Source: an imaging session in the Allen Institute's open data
# A learning curve without the learning: motor cortex under a 239-cell brain-computer interface

For twelve minutes or so this mouse failed more often than it succeeded. Then, within a few trials, its success rate went from 40% to 96%, and stayed there for over twenty minutes. It looks like a motor cortex discovering how to drive a machine. The neurons say otherwise. As a population they did not shift in the rewarded direction. The tissue had drifted six micrometres under the microscope, and one cell that counted against reward had dropped out of the calculation.

Underneath that accident, the circuit kept running a stable programme of its own. Some cells fire while water is far away, others as it comes near, and the field as a whole quietens once the mouse drinks. One neuron, which responds to the approach of the spout and also had the most power to advance it, turned this programme into a positive feedback loop.

## The system and the experiment

Layer 2/3 of motor cortex is a recurrent network that combines sensory input with signals about ongoing and planned movement. A brain-computer interface tests how flexible that network is, because the experimenter decides which activity earns reward. In the published form of this task, a single chosen neuron moves a water spout towards the mouth. Mice raise that neuron's activity within tens of trials while most of its neighbours change little (Daie and colleagues, 2026, bioRxiv preprint, PMC12991118).

Here an 11-month-old female mouse expressed the calcium indicator jGCaMP8s in excitatory neurons. The microscope followed 239 cell outlines, 125 µm deep in primary motor cortex, about 19 times a second for 36 minutes. About two-thirds showed clear calcium transients. Each of 199 completed trials began with the spout withdrawing and a tone sounding. The mouse had 10 seconds to bring the spout 10 mm closer, after which a lick released water. It succeeded on 152 trials.

Activity is given as percentage change from each cell's running baseline fluorescence. Descriptions of the population use 234 cells, leaving out three that were sometimes lost and two likely duplicates. All measurements come from this one session in one mouse.

## 1. The whole population held the controls, and held them loosely

No single neuron was in charge, although the session is labelled as single-neuron conditioning. The spout obeyed a weighted sum of the whole population. The weights were not saved, but they can be recovered from the moments at which the apparatus registered the sum as above threshold. The recovered sum predicted that state on 92% of held-out frames, against about 79% for always guessing "below". It also matched spout speed from trial to trial, with a correlation of 0.96.

About half the cells, 124, acted as accelerators and 115 as brakes. No cell carried more than about 2% of the total weight. Because the two groups nearly cancelled, a general rise in activity would achieve almost nothing. The cortex had to make one scattered half of its cells more active than the other half.

The resting circuit had no special tendency to do this. During two minutes of spontaneous activity, the sum varied about as much as it would with the signs dealt out at random (a variance ratio of 0.96). In the first 60 trials, about 65% of its variance was flicker from one frame to the next, too fast for a calcium signal and probably photon noise. Above threshold the spout averaged 5.4 mm per second. Well below threshold it still crept forward at 0.3 mm per second. Much of what the mouse felt the spout do was therefore unrelated to anything its neurons had done.

## 2. One lost brake cell was enough to produce the improvement

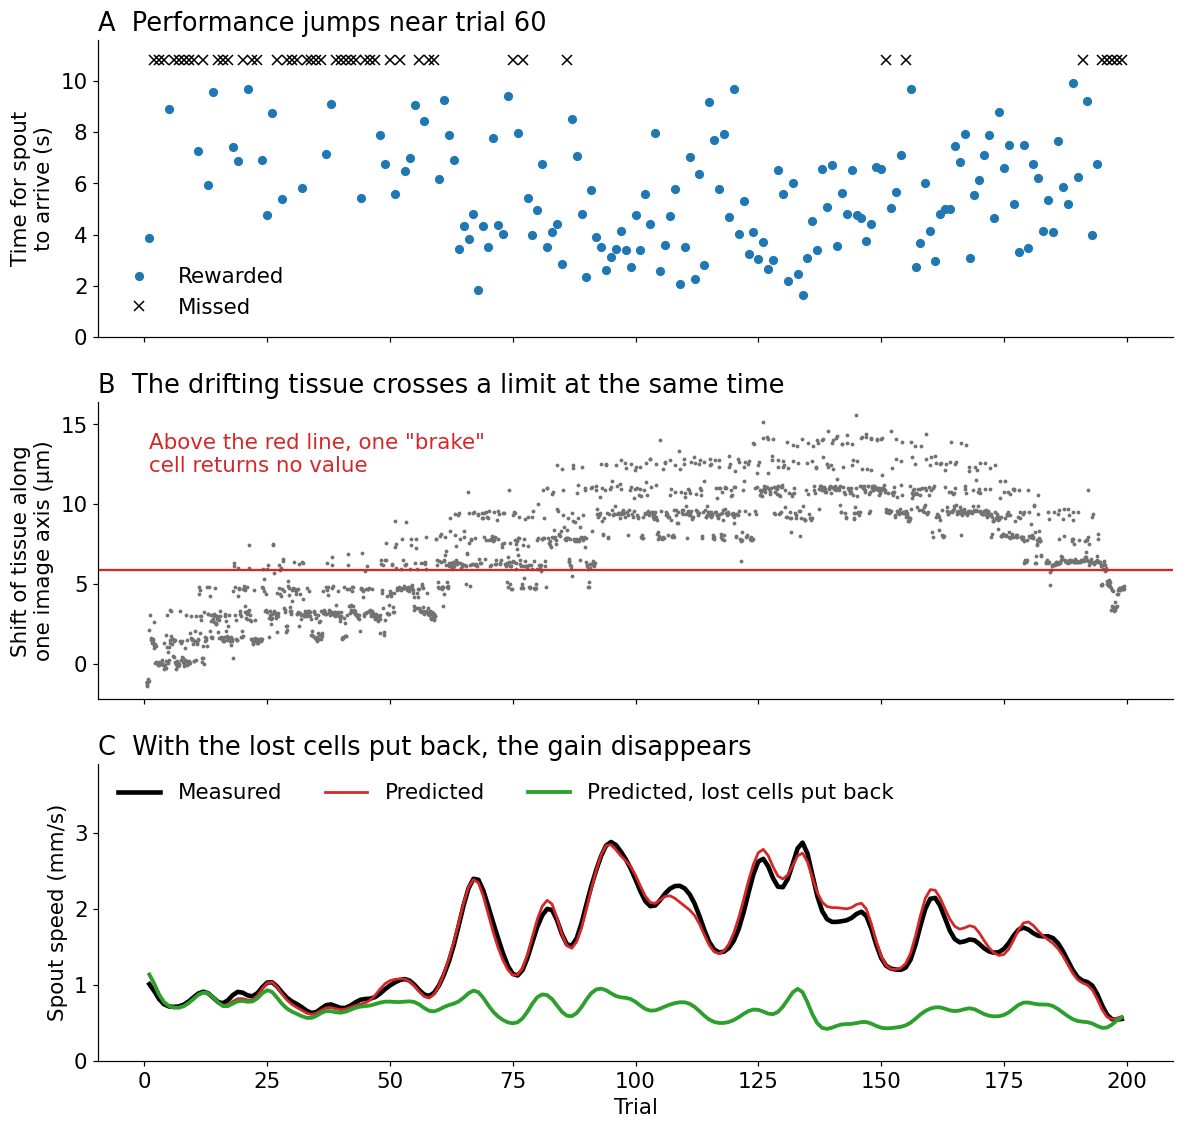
The mouse won 24 of the first 60 trials and 128 of the next 134. The median time for the spout to arrive fell from 7.0 to 4.9 seconds.

Meanwhile the tissue was sliding across the image, eventually by about 11 µm. The microscope moved the cell outlines to follow it. Whenever the shift exceeded 5.9 µm, one strong brake cell returned no value, presumably because its outline had run off the edge. That cell was missing for 5% of working time in the first 60 trials and for 95% in the next 134. Two more brake cells vanished at larger shifts.

The interface evidently treated a missing cell as a perfectly dark one. A real neuron glows even when silent, so this released the brake further than any inhibition could. Losing the three cells raised the control signal by 0.8, 0.3 and 1.0 of its standard deviation. Setting their brightness to zero predicts 0.7, 0.3 and 1.0.

This is enough to explain the gain. The activity of the first 60 trials, replayed through the recovered interface, earns 23 rewards, close to the real 24. The same activity with that one cell dark earns 53. Conversely, measured spout speed rose from 0.83 to 1.79 mm per second between the two periods, but with the lost cells put back at their typical brightness, predicted speed stays flat, at 0.72 and 0.70.

Near the end the tissue slid back, the brake cell reappeared, and the mouse missed all of the last five trials. This fits, but it is not a clean reversal. The contribution of the remaining cells also fell sharply in those trials, and the mouse may have been sated.

## 3. The neurons did not move in the rewarded direction

A circuit that was learning this task should strengthen its accelerators and weaken its brakes. These cells did neither. Compared at the same spout positions, a cell's change in activity after trial 60 was unrelated to its weight (correlation −0.09). Accelerators gained 0.6 percentage points on average and brakes 0.9. With the lost cells put back, the control signal was about a quarter of a standard deviation lower than before, partly because the whole field slowly brightened, for unknown reasons.

Individual cells changed in both helpful and unhelpful directions. The two with the largest responses at trial start were both brakes, and neither weakened. The response of one went from 29% in the first 60 trials to about 50% in mid-session and 43% in the last third. That of the other grew steadily from 13% to 30%. After a rewarded trial, the start of the next pushed the control signal down by about half a standard deviation.

The signal was most reliably high when it was useless. It was above threshold for 77% of the first second of drinking, against 20% of the time when it could move the spout. With the lost cells put back, the contrast remains at a lower level, 30% against 8%.

Other work suggests a reason for the lack of learning. Monkeys quickly learn interfaces that ask for patterns their motor cortex already tends to produce, and learn slowly or not at all when asked for others (Sadtler and colleagues, as reviewed and modelled in PMC6586365). An apparently arbitrary division of 239 cells, reported through noisy feedback, is plausibly of the hard kind. But this session cannot show that the task was unlearnable. After trial 60 the mouse was being paid almost regardless, and had little reason to change.

## 4. An approach neuron closed a positive feedback loop

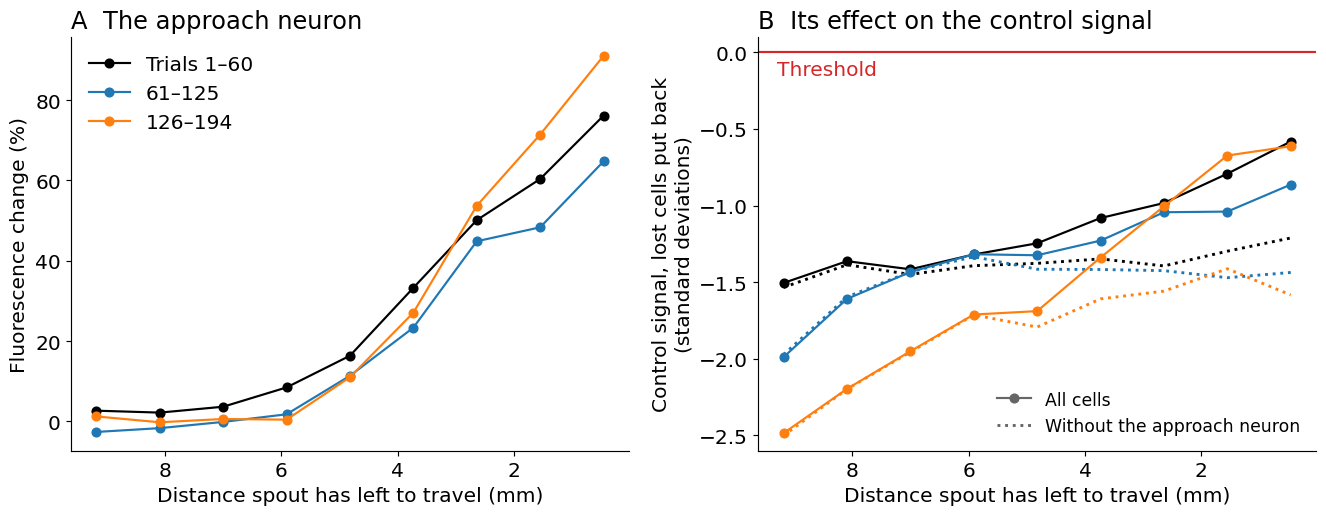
The strongest accelerator was also the cell that brightened most before reward. It sat near baseline while the spout covered the first half of its journey, then climbed steadily over the last 5 mm. In the first 60 trials it averaged 4% with the spout far away and 60% within the last 3 mm. It was brighter near than far on 159 of the 160 trials that allowed the comparison.

Spout position explained 46% of its variance on held-out trials, and time since the tone only 5%, although on rewarded trials the time left until arrival did nearly as well as position. It did not need water, since it also rose on 16 of 17 missed trials in which the spout came close. Nor was its tuning acquired during the session. Its near-spout activity was 60%, 52% and 71% in successive thirds.

Through the interface, a nearer spout meant a more active neuron, and a more active neuron brought the spout nearer. With the lost cells put back, this one cell supplied over 80% of the rise in the control signal between the first half of the journey and the last 3 mm in the first 125 trials, and 57% afterwards. Of the signal that actually drove the spout, it supplied half to two-thirds. Another fifth to a third was mechanical, because the brain shifted as the spout came near and brake cells dropped out. The loop could help finish a trial but could not start one, because the cell was quiet when the spout was distant.

Cause and effect are entangled in any such loop. Still, the cell's tuning to position stayed much the same when the lost brake doubled the speed of the spout, which suggests that it follows the spout. It is no simple distance gauge, however. It peaked at about 120% some 0.4 seconds after reward, then sank to about 20% with the spout still at the mouth.

The likely link is licking. The tongue made contact a median of 70 ms after the spout arrived, half of one lick cycle, as expected if the mouse was already licking the air. The brain's shift began about a second before reward and reached roughly 3 µm during drinking. The neuron could be driven by those movements, by touch or by expectation of water, and this recording cannot separate them. A surge just before reward, in the cell with the most control, can evidently arise without being learned that day.

## 5. The field builds up before water and quietens during drinking

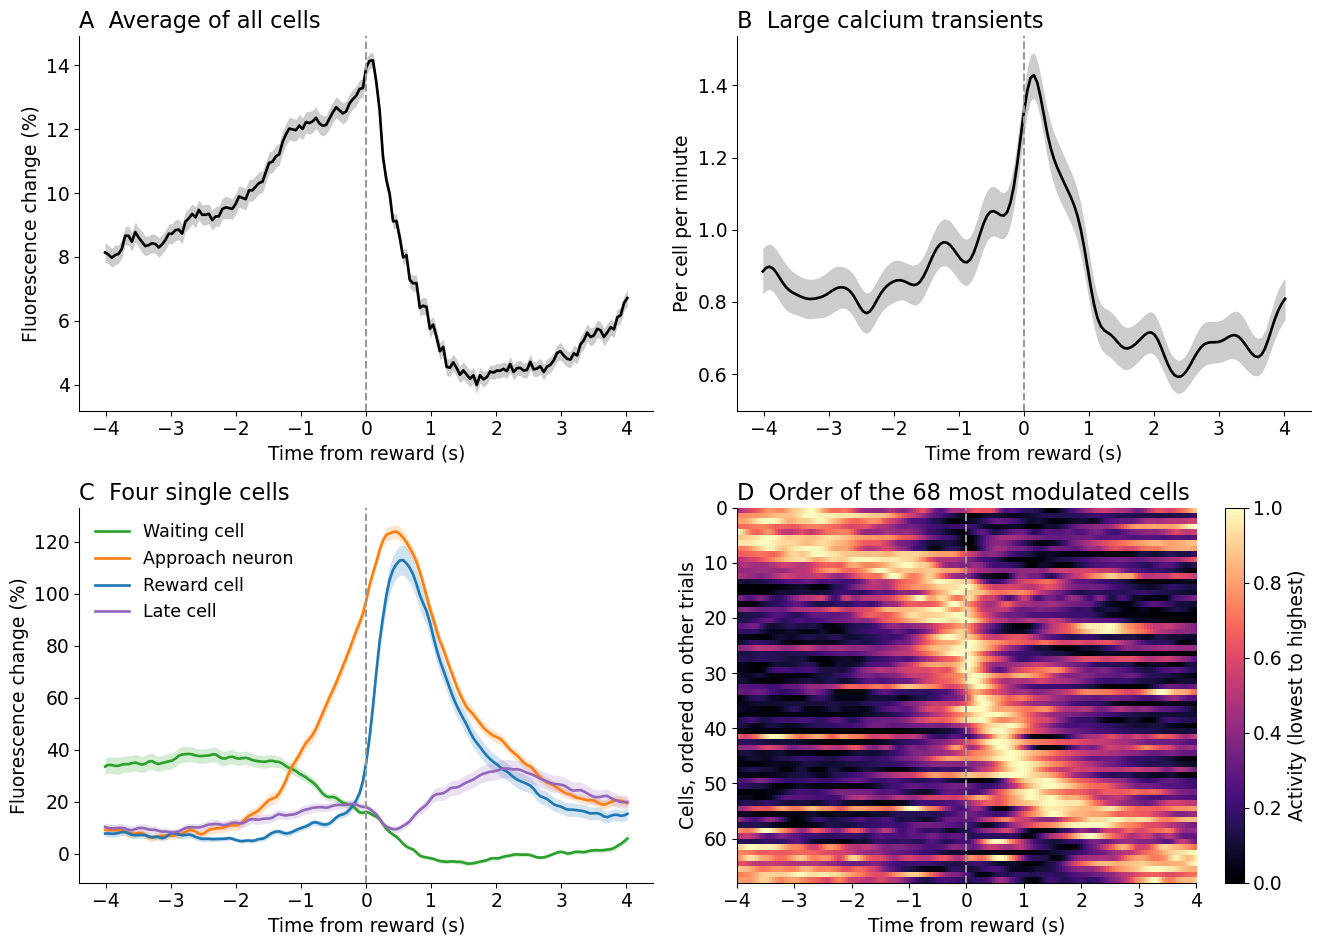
Average fluorescence rose from 6.6% before a trial to 12.6% in the last second before reward. It peaked 0.1 seconds after the valve opened, had made half of its descent by 0.5 seconds, and bottomed out at 4% after 1.7 seconds. It fell on every one of 151 usable rewarded trials. Comparing the last second of approach with the period 1.5 to 3 seconds after reward, 196 of 234 cells dimmed and only 7 brightened, beyond what randomly shifted event times produce.

The mouse was still licking, at about seven licks per second, through most of this fall. One second after reward it was licking on 98% of trials. The average signal thus follows the getting of water more than the rhythm of drinking it.

Brain movement does not explain the average fall. It was 8.1 percentage points overall, and 7.6 in frames where the outlines had just been realigned, with changes in depth allowed for. Most of it, however, does not belong to the individual cell bodies. The third of outlines with the least sign of their own transients built up nearly as much and dimmed just as much, which points to the surrounding mesh of axons and dendrites. With that shared signal removed, 80 cells still fell and 47 rose, and only 11 and 8 of them did so by more than ten points.

Large calcium transients, which probably mark bursts of spikes, tell a milder and later story. They occurred 1.0 times per cell per minute just before reward, 1.25 times in the first second after it, and 0.66 times in the later period, about the same as between trials. The extra bursts after reward came largely from one cell. The rest kept roughly their earlier rate for that second, while the background was already dimming. One guess is that reward ends a widespread drive linked to effort or anticipation, while a separate input excites a few cells. Local inhibition or changes in blood volume could also contribute to the dimming.

## 6. A few strong cells divide the trial into stages

Against that shared background, individual neurons take turns. Two prominent "waiting" cells switch on at trial start, the stronger reaching half its peak 0.10 seconds after the tone and the other within 0.4 seconds. They stay active while the spout is distant. As it comes close they are suppressed, the stronger from 38% to 15% in the last millimetre, and after reward both sit at baseline.

The approach neuron takes over, reaching half its peak 0.46 seconds before reward. The strongest reward cell follows, reaching half its peak 0.10 seconds after the valve opens and roughly doubling in brightness. It responded clearly on 77% of rewards and showed no average response when a trial timed out. A late cell reaches half its peak about a second after reward and crests at 2.2 seconds, as licking ends. Such large responses were rare. Only five cells gained more than ten points from the last second of approach to early drinking.

The order extends beyond these examples. Among 68 clearly modulated cells, peak times in one half of the trials predicted those in the other half, with a rank correlation of 0.57 and a median discrepancy of 0.28 seconds. Twenty-six of them peaked in the first second after reward. Their time courses in the first 60 trials resembled those after trial 130 (median correlation 0.70), so the outline of the sequence predates the jump in performance.

The sequence need not be generated within this network. Waiting, reaching with the tongue, tasting and stopping follow one another anyway, and cells that receive different inputs would inherit that order. About a third of the modulated cells closely mirrored the brain's own shift, so their timing may reflect either licking or leftover movement of the image.

## 7. Reward switches the waiting cells off, and a miss leaves them running

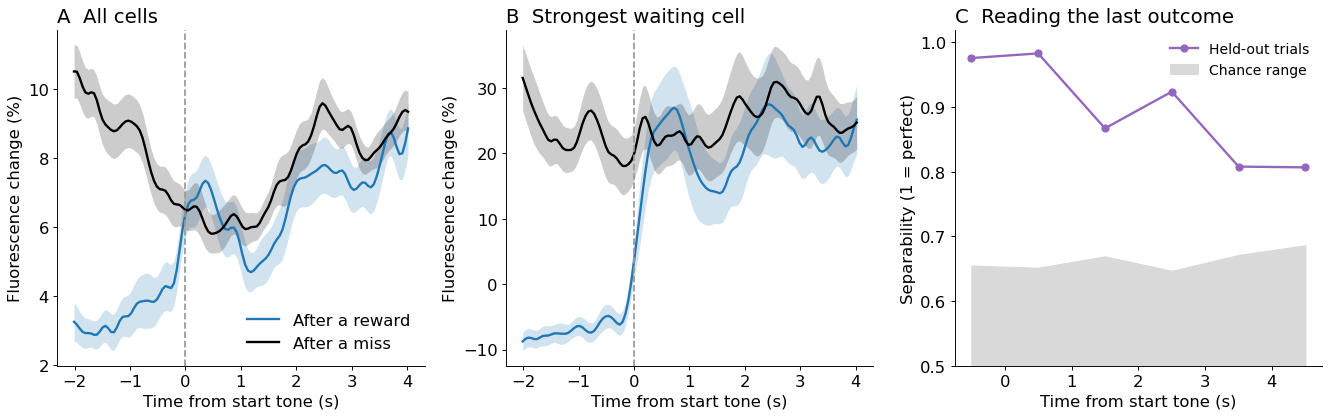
The response to a new trial depended on how the last one ended. The first 60 trials give the fairest comparison, with 23 starts after a reward and 36 after a miss.

After a reward, the strongest waiting cell lay at −6% and jumped to 21% when the trial began. After a miss, it was already at 23% and did not respond at all. It reached the same level by either route. The population average also converged, rising 2.8 points after a reward and falling 2.0 after a miss, to end at almost the same value. The second waiting cell was less tidy, remaining lower during the first second after a rewarded trial and catching up by the third.

What looks like a response to the tone is thus better described as a return to a waiting state, which a failed trial does not switch off. The tone is not even its first trigger. The population began to rise about 0.1 seconds before the sound, shortly after the spout started to withdraw. The waiting cells may simply signal that water is out of reach, or a posture that the mouse holds while it is.

The finer pattern across the field kept a longer trace than the average did. On a scale where 0.5 is chance and 1 is perfect, it separated previous rewards from previous misses at 0.98 in the first second of the new trial. It still scored 0.81 in the fifth second, when shuffled outcomes rarely exceeded 0.69. Spout position and the outcome of the current trial did not account for this.

The trace need not be a memory held by these neurons. The third of outlines with the least sign of their own transients did about as well, scoring 0.92 and 0.81. Some cells excited by reward stayed bright for several seconds, but slowly clearing calcium, the surrounding mesh or blood flow after drinking could all carry the difference. The pause between trials was also longer after a reward, about 4 seconds against 1.6, because it included drinking and a wait for the control signal to subside. The trace brought no evident benefit: the mouse won 8 of 23 trials after a reward and 15 of 36 after a miss.

## What this session adds

The firmest result is that success more than doubled while the recorded population did nothing more to earn it. Its activity was organised around the approach of water and its consumption, and the interface read that activity through weights that were largely indifferent to it. Where the two happened to agree, in the approach neuron, the result resembled skilled control. Where they disagreed, in the waiting cells, the circuit went on working against its own reward for the whole session.

It remains a guess that the same cells would have adapted under steadier feedback or continued failure. Earlier training in this mouse is unknown, and may be where the approach response came from.

